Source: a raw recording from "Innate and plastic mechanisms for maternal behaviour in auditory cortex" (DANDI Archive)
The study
Mouse pups away from the nest emit ultrasonic distress calls, and virgin females can learn to retrieve them while co-housed with a mother and litter. The authors imaged calcium in excitatory or inhibitory neurons of female auditory cortex during pure tones, recorded pup calls and calls morphed in tempo, to ask how much call sensitivity is innate and how experience and oxytocin shape it.

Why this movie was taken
It is one of many recordings, and was not chosen for what it shows. This C57BL/6 virgin was never co-housed with pups; she is a control for hearing calls under the microscope on three consecutive days, and this is day 3. Prototypical calls (most common interval between syllables; file label 71b, j6a, 61f) were played, but sound times are not stored. One grey panel shows in vivo two-photon imaging of a calcium indicator (type not recorded) in excitatory neurons; cells brighten as calcium rises with firing. The clip is 230 frames, 0 to 58.62 s, about 0.26 s apart, from raw frames 49-282 of 1220. A 5-frame running mean (1.3 s) blurs onsets; slight spatial smoothing, fixed contrast. Motion and bleaching are uncorrected; flickering grain is photon noise. Scale unknown; orientation may be rotated or mirrored.

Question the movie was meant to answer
Do excitatory neurons in this pup-naive female change in brightness during a session of prototypical calls, and if so which cells, when and for how long?

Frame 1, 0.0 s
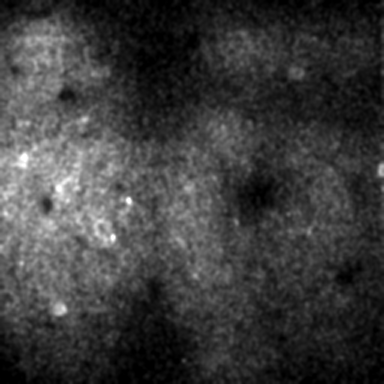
Excitatory neurons of auditory cortex carry a calcium indicator here, so each cell reports its own firing: spikes open voltage-gated calcium channels, calcium enters and the indicator brightens, then dims over roughly a second or so as pumps and buffers clear it. Sound reaches these cells through the auditory thalamus and recurrent cortical connections, while local inhibition, invisible here, usually keeps excitatory firing sparse. The test is whether prototypical pup calls drive any of these cells in a female who has never lived with pups but has heard calls on earlier days.

At the start, most signal comes from neuropil, the felt of dendrites and axons, which glows diffusely and most strongly in one half of the field. Few somata stand out. One neuron forms a clear ring, its cytoplasm labelled around a dark nucleus, as expected of an indicator kept out of the nucleus, with a compact bright spot at its edge. A few rounder, filled bodies could be cells cut off-centre or cells with indicator in the nucleus. Small bright puncta are probably processes in cross-section, though autofluorescent granules are possible. Small dark holes are probably vessels or unlabelled somata; the broad dark regions are probably shadows of overlying vessels. One frame cannot separate firing from high resting expression, so this is a reference to compare against, not a proven resting state.

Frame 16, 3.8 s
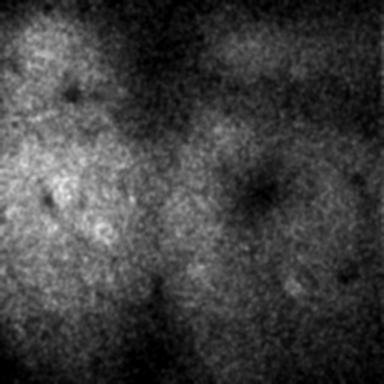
Several excitatory neurons are probably clearing calcium after firing that preceded the clip, because well-separated bodies dim together. The filled cell body below the ring neuron, a body on the dimmer side, another cut by that side's outer margin and a spot below the upper vessel-like hole all stand out at 0 s and lose more than half of their excess brightness by about 2 s. The main vessel-like holes stay dark and hardly move over this time, so a change of plane explains this smooth, shared fade less well. What drove the firing lies before the clip.

The brain also moves a little in depth. The spot on the ring's edge goes within a second, a neighbouring punctum vanishes and partly returns, and a small dark hole near the ring fades by 1.3 s, returns by 2.6 to 3.1 s and blurs again by 3.8 s, which calcium cannot explain. A faint body that appears on the dimmer side by 3.8 s could be firing or newly in plane. The ring neuron stays visible throughout, its centre more filled at 3.8 s, as expected if the plane now cuts nearer its cap.

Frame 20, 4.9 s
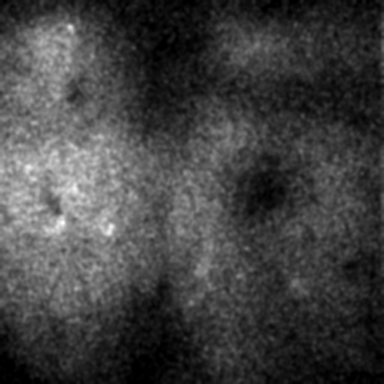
The tissue now slides sideways as well as in depth, and this continues to mask any calcium response. From about 4.1 s the whole field moves together, reaching roughly a quarter of the ring neuron's diameter by 4.9 s, as a postural movement or other body motion could cause. The filled profile beside the small dark hole loses its outline from 4.1 s and merges into neuropil by 4.6 s, and the ring neuron also breaks up. Unlabelled structures change in parallel: that hole stretches into a slanted slit, as an obliquely cut vessel might, and dark holes elsewhere grow fainter. The faint body on the dimmer side also fades, so silencing of individual neurons is not needed to explain these losses.

At 4.9 s compact bright spots appear at the end of the slit, at the ring neuron's displaced site and at a distant site in the brighter half. Near-synchronous firing, perhaps to a call, is possible, but their small size and the changing holes favour processes or cell edges entering the plane. Whether they decay while the holes stay fixed will be a better test.

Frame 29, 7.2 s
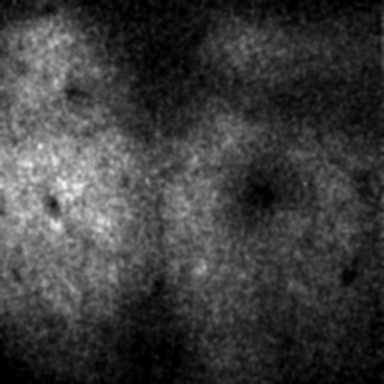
The tissue makes its largest displacement and then begins to return, so the spots that appeared together still do not qualify as a call response. From 5.1 to 5.9 s the whole field lies sideways by about a third of the ring neuron's diameter, and the vessel-like holes lose much of their darkness. Allowing for that shift, one spot lies just beside the main hole and the other on the ring neuron itself. Both are brightest at 5.1 to 5.6 s and fall sharply by 6.1 s; the distant spot fades over the same period. By 7.2 s the main hole is compact and dark again, other vessel-like holes sharpen and about half of the sideways shift is undone.

Most of the field brightens by roughly a tenth during the displacement. Dark holes and vessel shadows brighten with it, while a neuropil patch at the far side does not, which fits another slice of tissue better than shared neuropil activity. Movement and firing can coincide, so some calcium rise remains possible. One small body on the dimmer side stays visible without a distinct transient, giving no evidence of a burst there.

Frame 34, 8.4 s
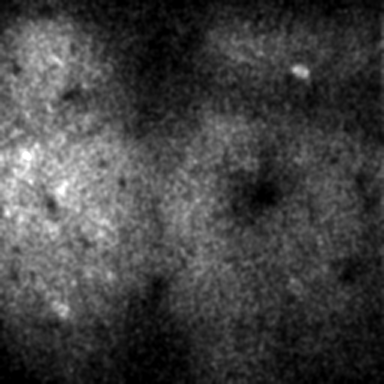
A group of excitatory neurons and the neuropil around them now brighten together, probably in a shared burst of firing. The compact body on the dimmer side is absent at 7.4 s, faint at 7.7 s and brightens steadily to 8.4 s, standing far above its surroundings. Over the same second the filled body at the lower edge of the brighter half, the spot below the upper vessel-like hole and a cluster of bright profiles in that half rise too, mostly at sites that faded together in the first 2 s. Neuropil gains about 8% overall by 8.4 s and about a fifth in the dim region around the compact body, as expected if many axons and dendrites load with calcium at once.

Reappearance of the same bodies favours firing over chance sectioning. Movement still contributes: the field is sliding back from its displacement, new dark holes open and an older vessel-like hole on the dimmer side blurs, while the small body noted earlier there fades out. A call could drive such an event, and a startle to it could also move the animal, but without sound times this is a guess.

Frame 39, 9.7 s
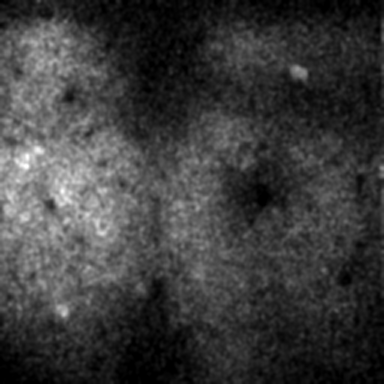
The shared event peaks and passes, with neuropil leading and the neurons outlasting it. Neuropil is brightest at about 8.7 s, has lost half of its rise by 9.2 s and is back near its earlier level by 9.7 s. The compact body on the dimmer side peaks at 8.7 to 9.0 s, then dims gradually but still stands well above its neuropil at 9.7 s; the body at the lower edge of the brighter half peaks later, near 9.2 to 9.5 s, and another at the dimmer side's outer margin is still brightening. Brief, widespread input driving somata whose calcium clears more slowly would give this order, whereas a depth jump should change them together. In visual cortex, neuropil signal likewise pools many axons and dendrites and responds more reliably than single somata [PMC5519560].

The tissue did not hold entirely still. A second small hole opens from about 9.2 s and another fades by 9.7 s, and the brightest cluster resolves into two parts, so small depth changes alter some profiles. Population firing, perhaps to a call, is therefore the better reading, though its trigger is not recorded.

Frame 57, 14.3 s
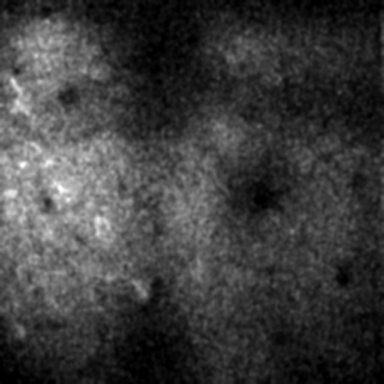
The neurons of the shared event now clear their calcium, each in its own place. The candidate neuron on the dimmer side falls to half by about 10.5 s and fades into its surroundings near 12.8 s; the body near the lower edge of the brighter half and most of the bright cluster fade by about 11.3 s, and the body at the dimmer side's outer margin does so too after peaking near 10 s. The main vessel-like holes hold their places, so parallel decay in separate cells fits clearance after firing better than drift out of the plane. The first neuron's slower fade could mean continued spikes or slower clearance.

The clear ring that emerges in the brighter half by 12.8 to 13.6 s is probably the ring neuron cut through its nucleus. By 14.3 s its outline elongates, the upper vessel-like hole broadens, and a thin branched process, probably a dendrite, appears beyond that hole, absent at 13.6 s. Spikes invading a dendrite could light it up, but the altered profiles around it favour a new depth. Neuropil stays near its earlier level, so no second shared event is evident.

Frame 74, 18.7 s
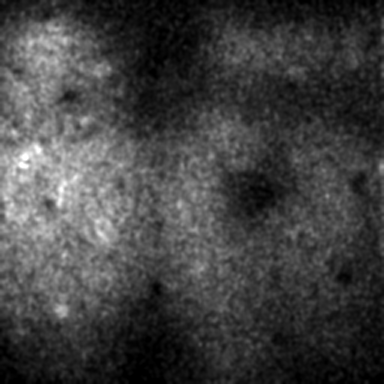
A second shared event begins as this interval ends, about 10 s after the first. Neuropil starts to brighten near 18.0 s and is up by about 8% at 18.7 s. The body near the lower edge of the brighter half, the spot below the upper vessel-like hole, the paired spots of the bright cluster and the body at the dimmer side's outer margin, all members of the first event, rise with it, and the dimmer-side body brightens more weakly. The same neurons firing again with their neuropil explains this better than a chance depth change, though the lower vessel-like hole fades and the ring neuron's outline slants by 18.7 s, so some movement probably accompanies it.

Before that, changes are local. The branched process fades at 15.1 s and is gone by 15.9 s, along with a short process near the lower edge, which fits a change of plane. A small body near the brighter half's upper margin brightens from about 16 s to 17.5 s and eases, and a punctum at that half's margin appears by 15.9 s, peaks around 16.4 to 17.2 s and is lost by 17.9 s. Either could be independent firing, since neither coincides with the shared rise. The ring neuron gives no distinct transient.

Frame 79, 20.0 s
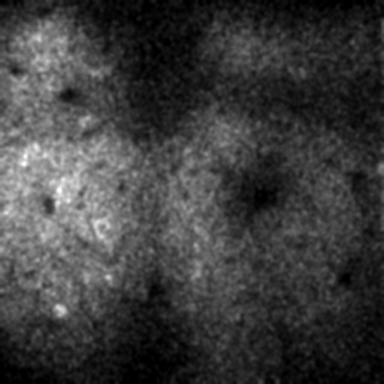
The second shared event crests and begins to clear in the same order as the first: neuropil, then neurons. Neuropil peaks near 18.9 s, 10.2 s after its earlier peak, and has lost half of its rise by 19.7 s. The dimmer-side and outer-margin bodies peak near 19.2 s, the spot below the upper vessel-like hole near 19.5 s, and the body at the lower edge of the brighter half brightens to 19.7 s before easing by 20.0 s. Delays of several tenths of a second between neuropil and somata argue for calcium, since a depth shift would move them together. The dimmer-side body rises only about a third as much as before, either firing less or sitting less fully in the plane.

The ring neuron keeps nearly constant brightness and regains a round outline with a dark centre from 19.5 s, so it takes no visible part. The lower vessel-like hole deepens and small dark holes open nearby, which shows that slight depth change continues alongside. Two matching events at this spacing suggest a repeated stimulus such as calls, but two cycles cannot exclude a spontaneous rhythm.

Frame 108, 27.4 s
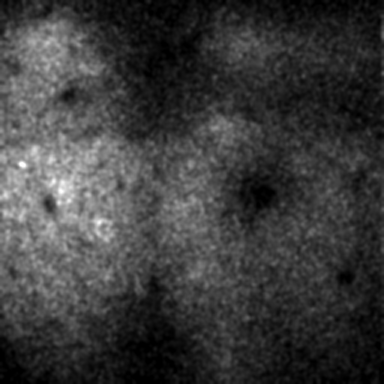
The neurons of the second shared event clear their calcium and then stay quiet. The body near the lower edge of the brighter half is hard to see by 21.2 s, while the spot below the upper vessel-like hole and the bodies on the dimmer side and at its outer margin fall to half between about 20.5 and 21.2 s. The main vessel-like holes stay dark, so this repeats the parallel decay seen after the first event and favours clearance over loss from the plane. Small holes near the ring neuron do vanish and others sharpen, so depth still changes slightly.

The ring neuron becomes a slanted streak at 22.5 s, a filled profile at 23.6 s, and a ring with a dark centre again by 26.1 s. This is probably one cell cut at successive depths, not bursts of firing.

A punctum in the brighter half strengthens from 23.6 s and stays intense to 27.4 s. Sustained activity in a bouton or dendrite could do this, but so could a resting bright process or autofluorescent granule. Neuropil shows no further shared rise here, which leaves a quiet gap between events.

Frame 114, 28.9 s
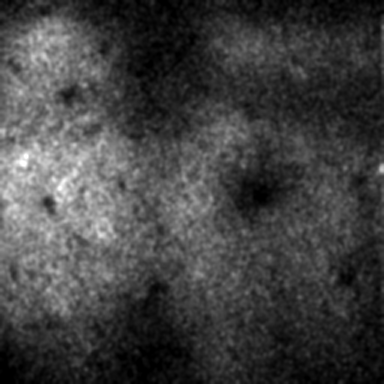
A third shared event begins on the same beat as the first two. From 27.4 to 28.2 s the field is quiet, with the ring neuron's dark centre and the lower vessel-like hole holding their shape. Neuropil then brightens steeply, halfway up by about 28.4 s and still rising at 28.9 s, again roughly 10 s after the last onset. The persistent punctum becomes a broader double spot by 28.9 s because its neighbour, a member of the earlier events, brightens beside it. The body at the dimmer side's outer margin emerges by 28.7 s and strengthens, and the dimmer-side body and the spot below the upper vessel-like hole begin to return.

The main holes barely move and the lower one stays dark, so calcium entering many axons, dendrites and a few somata explains the rise better than movement. Some structures do change plane: the bright cluster beside the lower hole is redrawn as a slanted streak, probably a process, a small hole nearby deepens and the vessel-like hole on the dimmer side blurs. A regularly repeated sound such as a call is now the likeliest trigger, though no sound time confirms it.

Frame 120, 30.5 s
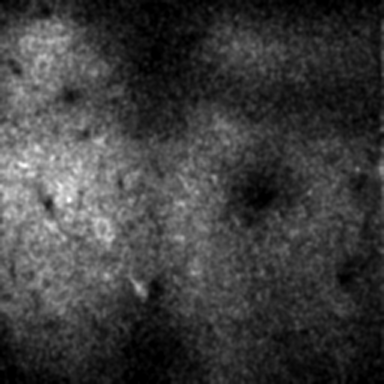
The third shared event peaks and clears, while one new candidate follows its own course. Neuropil is brightest near 29.2 s, 10.2 s after the second peak, and half down by 30.2 s. The dimmer-side and outer-margin bodies peak near 29.2 to 29.4 s, and the lower-edge body and the spot below the upper vessel-like hole near 29.4 to 29.7 s, before starting to dim. The persistent punctum shrinks to a weaker streak as its bright neighbour fades. The lower vessel-like hole stays dark throughout, so repeated firing of the same set is the better reading. The dimmer-side body's rise is smaller again.

A tapered profile beside the dark hole at the lower edge of the brighter half is faint at 29.4 s and strengthens steadily to 30.5 s, after neuropil has begun to fall. It could be a soma leading into a dendrite, or a dendrite alone. A burst could fill it with calcium, but the lower vessel-like hole gains a thin dark tail with a bright process alongside, as if an obliquely cut vessel were entering the plane. The ring neuron, indistinct at 29.2 to 29.4 s, regains its dark centre by 30.2 s and shows no burst.

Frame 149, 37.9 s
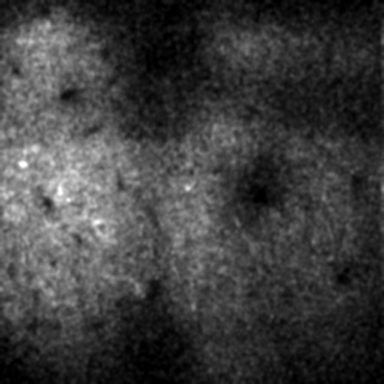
The tissue probably moves repeatedly between a few depths, and the tapered candidate neuron comes and goes with it, so a burst is not needed to explain it. Its profile is strong at 30.5 s, faint at 31.7 to 33.0 s, strongest at 34.3 s, then weakens by 36.6 s. Meanwhile the unlabelled lower vessel-like hole is drawn out at 30.5, 34.3 and 35.3 s but compact at 31.7, 33.0 and 36.6 s. That match favours depth, though repeated firing during movement remains possible.

The persistent punctum is lost at 31.7 s, intense again at 33.0 s, weaker at 36.6 s and intense at 37.9 s, always in one place. It is probably a stable bright process or granule sampled intermittently.

The ring neuron blurs at 34.3 s and re-forms by 35.3 s without a distinct burst. A spot on its edge at 37.9 s, with a small hole opening nearby, suggests another depth change. Brief spots elsewhere could be firing in processes, but neuropil shows no shared rise.

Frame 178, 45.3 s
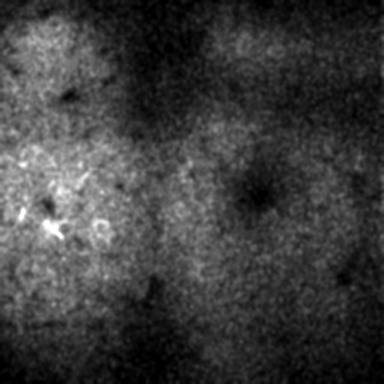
A weak fourth shared event passes on the expected beat, and later one set of processes brightens off it. Neuropil crests near 39.4 s, 10.2 s after the third peak, with a rise of only a few percent overall but nearly a tenth in the dimmer side's far neuropil. The bodies on the dimmer side, at its outer margin and at the lower edge of the brighter half, and the spot below the upper vessel-like hole, follow with small rises near 40 s. Weaker drive, adaptation or a slightly different plane could reduce the response.

The strongest single change comes several seconds later. A branched profile beside the lower vessel-like hole, probably a dendrite or its junction with a soma, is absent at 44.0 s but by 45.3 s is the brightest structure yet seen, with a short rod-like process nearby and a fainter slanted one beyond the hole. Spikes invading one neuron's dendrites could light several branches, though whether they share a cell is unknown. The lower hole and the ring neuron's dark centre largly hold, but a small hole sharpens and a spot beside the lower hole is gone, so depth change remains possible. Neuropil shows no general rise with it, so this looks independent of the shared beat.

The ring neuron blurs to a spot near 41.5 s and re-forms by 42.7 s, probably another excursion.

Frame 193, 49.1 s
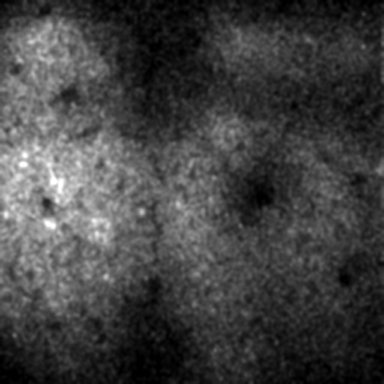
The branched profile beside the lower vessel-like hole, still the strongest local firing candidate, partly passes its decay test, and a fifth shared rise then begins. The profile grows brighter and fuller to 46.1 s, then dims in place to a faint patch by 47.9 s while the hole stays dark and nearly fixed. A burst followed by calcium clearance could do this, and thin branches fading before the thicker body would fit their larger surface for extrusion. However, the ring neuron's outline breaks up at 46.6 to 47.1 s and re-forms by 47.9 s, so a depth change probably contributes. The slanted process is lost by 46.1 s and the rod by 46.6 s, weakening the idea that all belonged to one firing cell.

From 48.6 s a thin process with a bright swelling and a short rod appear beyond the hole, while a dark, vessel-like line sharpens between the two halves, so a new plane probably exposes them. The branched profile's site also re-brightens as a compact spot at 49.1 s. Over the same time neuropil climbs across most of the field, halfway up by about 48.9 s and again near 10 s after the previous onset, so the shared response is probably returning.

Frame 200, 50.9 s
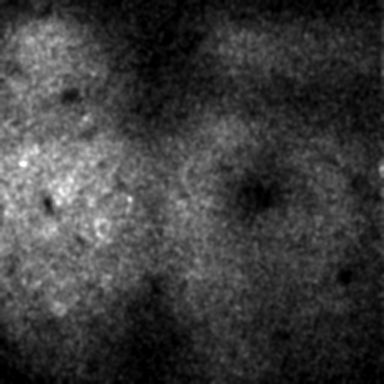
The fifth shared event is the strongest in neuropil and again recruits the same neurons. Neuropil peaks near 49.7 s, 10.2 s after the fourth peak and roughly an eighth above its level before the event, and is half down by 50.4 s. The body at the dimmer side's outer margin and the paired spots of the bright cluster peak near 50.2 s, the spot below the upper vessel-like hole at 50.2 to 50.4 s, and the lower-edge body near 50.9 s. That spot has brightened in every earlier event, so it is probably a cell or process firing with the group and not a punctum crossing the plane. The dimmer-side body now rises only slightly, by less than a tenth of its first response, through adaptation or gradual loss from the plane.

Depth change accompanies the event. The thin process with its swelling and the neighbouring rod merge into a diffuse patch by 50.2 s, the spot at the branched profile's site fades, the lower vessel-like hole narrows to a slit and the dark line between the halves blurs. The ring neuron keeps its dark centre without a burst. Five events so evenly spaced point to a timed stimulus, probably the calls.

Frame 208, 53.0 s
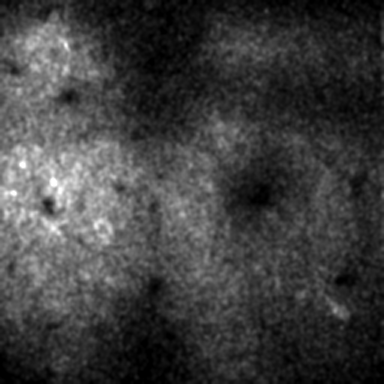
The neurons of the fifth event settle, and the tissue then probably makes another depth excursion. The lower-edge and outer-margin bodies lose half of their rise by 51.5 to 52 s, in line with calcium clearance after the earlier events. A tapered profile on the dimmer side, likely a soma with a dendrite or a thick process, emerges beside the vessel-like hole there at 51.7 s, strengthens by 52.0 s and stays bright to 53.0 s. A burst could do this, but that unlabelled hole changes from round to drawn-out over the same interval, favouring a new plane.

By 52.7 to 53.0 s, spots appear around the lower vessel-like hole, a slanted process lies below it and another thin process shows in the upper part of the brighter half. The dark line between the halves also returns, so these are probably newly sectioned processes. Neuropil brightens slowly by about 5% from 51 to 53 s. This gradual climb falls off the regular beat and lacks its usual cells, so depth change or a shift in arousal fits better than a call response.

A spot beside the ring neuron peaks near 51.2 to 51.7 s and is gone by 52.7 s, a possible local transient. The ring neuron brightens slightly around 51.7 to 52.0 s, then eases, too weakly to call firing.

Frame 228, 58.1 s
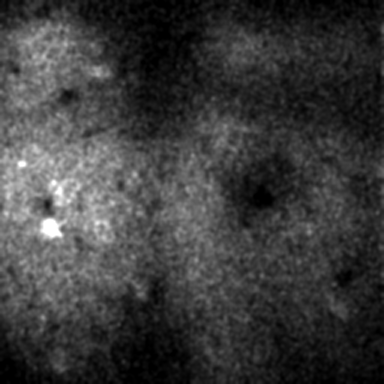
One neuron beside the lower vessel-like hole now gives the brightest single-cell signal so far, apart from the regular shared events. After fading to a diffuse patch at 54.8 s, it gains a body and thin branch by 55.5 s, and by 56.3 s is an intense soma with several short dendrites. A burst, admitting calcium through soma and dendrites together, could do this. The soma stays intense to 58.1 s, but it fills the display range, which hides any early decay, while the hole largely keeps its place and the ring neuron blurs and re-forms.

Depth change still contributes. A nearby rod and a slanted process beyond the hole return with the soma near 56.8 s, the same arrangement that appeared with the earlier branched profile at this site, so either one neuron fires again or the same plane returns. Dendrites then shorten from view, and the tapered profile on the dimmer side, strongest around 55 to 56 s, nearly vanishes by 58.1 s as its neighbouring hole changes.

A small body near the upper margin of the brighter half peaks around 55.5 s and dims gradually, and a spot on the dimmer side flashes near 56.8 s. Neuropil's slow brightening crests near 54 s and subsides by about 57.5 s, without the brief shape or the cells of the shared events.

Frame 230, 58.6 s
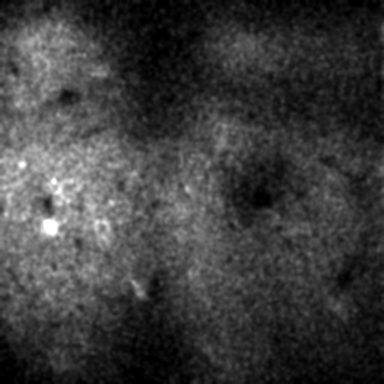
The brightest neuron, beside the lower vessel-like hole, still holds high calcium or simply high indicator when the clip ends, so its decay test stays unfinished. Its soma remains intense while its short dendrites disappear and its outline shrinks to a smaller, rounder profile by 58.6 s. Faster calcium clearance from thin dendrites could do this, but the plane is probably also leaving them. The slanted process at the lower edge of the brighter half sharpens, the ring neuron lengthens with its dark centre intact, and the dark line between the halves fades, while the lower hole largely holds its place.

Over this minute, neuropil and a small, recurring set of neurons brightened together five times, about 10.2 s apart, each time for one to a few seconds, while the ring neuron took no visible part. That regularity is what repeated sounds would produce, so call-driven responses in this pup-naive female are likely, though without sound times they remain inferred. The bright soma and several other profiles followed their own times, with depth shifts in between. The next shared rise would fall just after the clip ends.

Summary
Excitatory neurons of auditory cortex report firing here through calcium: spikes admit calcium, the indicator brightens, then clearance dims it. Neuropil, the mixed signal of many dendrites and axons, brightened in five brief events peaking at 8.7, 18.9, 29.2, 39.4 and 49.7 s, about 10.2 s apart. Four were clear, adding roughly 7 to 13%; the one at 39.4 s was weak. A small set of bodies rose with them: one on the dimmer side, one at that side's outer margin, one at the lower edge of the brighter half and a spot below the upper vessel-like hole, joined by paired spots in the brighter half in the four clear events. Neuropil usually peaked first and fell within about 1 s; most bodies peaked up to about a second later and dimmed more slowly. The same bodies were already dimming together at 0 s, as after an earlier event.

One ring-shaped neuron blurred and re-formed without a distinct burst. A neuron beside the lower vessel-like hole brightened off this beat, at about 44.5-47.9 s and from 55.5 s to the end.

The tissue also moved. A sideways slip of about a third of a cell diameter at 4-7 s brightened much of the field and filled the vessel-like holes, and smaller depth changes brought processes in and out of view.

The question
Yes, some excitatory neurons change brightness. The recurring bodies do so for one to three seconds at each shared event, with neuropil; compare 8.4, 18.7, 28.9 and 50.2 s with 6.7, 16.6, 26.6 and 48.4 s. The neuron beside the lower hole changes later and separately. The even spacing makes responses to regularly repeated calls likely, but this is inferred: sound times are missing, and movement evoked by a sound could also contribute. Another naive female given prototypical calls showed a weaker beat near this period. One control animal who had heard calls on earlier days cannot show how much sensitivity is innate. In other work, pup ultrasonic calls recruited many more auditory cortical neurons in mothers than in naive females [PMC5830453].

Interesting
1. The five shared events keep their spacing to within about a frame or two. Repeated calls are the likeliest cause (moderate to high confidence); a spontaneous arousal rhythm near 0.1 Hz is less likely at this regularity. In other mice, sounds evoke small stereotyped movements that drive cortical activity [PMC9905016], so video of the face with sound times would separate hearing from movement.

2. The dimmer-side body's response shrinks at each event, to less than a tenth by the fifth, while the outer-margin body's does not fall steadily. This could be cell-specific adaptation to a repeated call or slow drift of that cell from the plane (low confidence). A calcium-independent second label and an interposed different sound would tell.

3. The neuron beside the lower hole appears twice with the same rod and slanted process nearby, at 45.3 and 56.8 s. I favour some firing, with low to moderate confidence, because the hole stayed nearly fixed; one bright cell re-entering the plane is possible. Imaging across several depths at once would separate these.

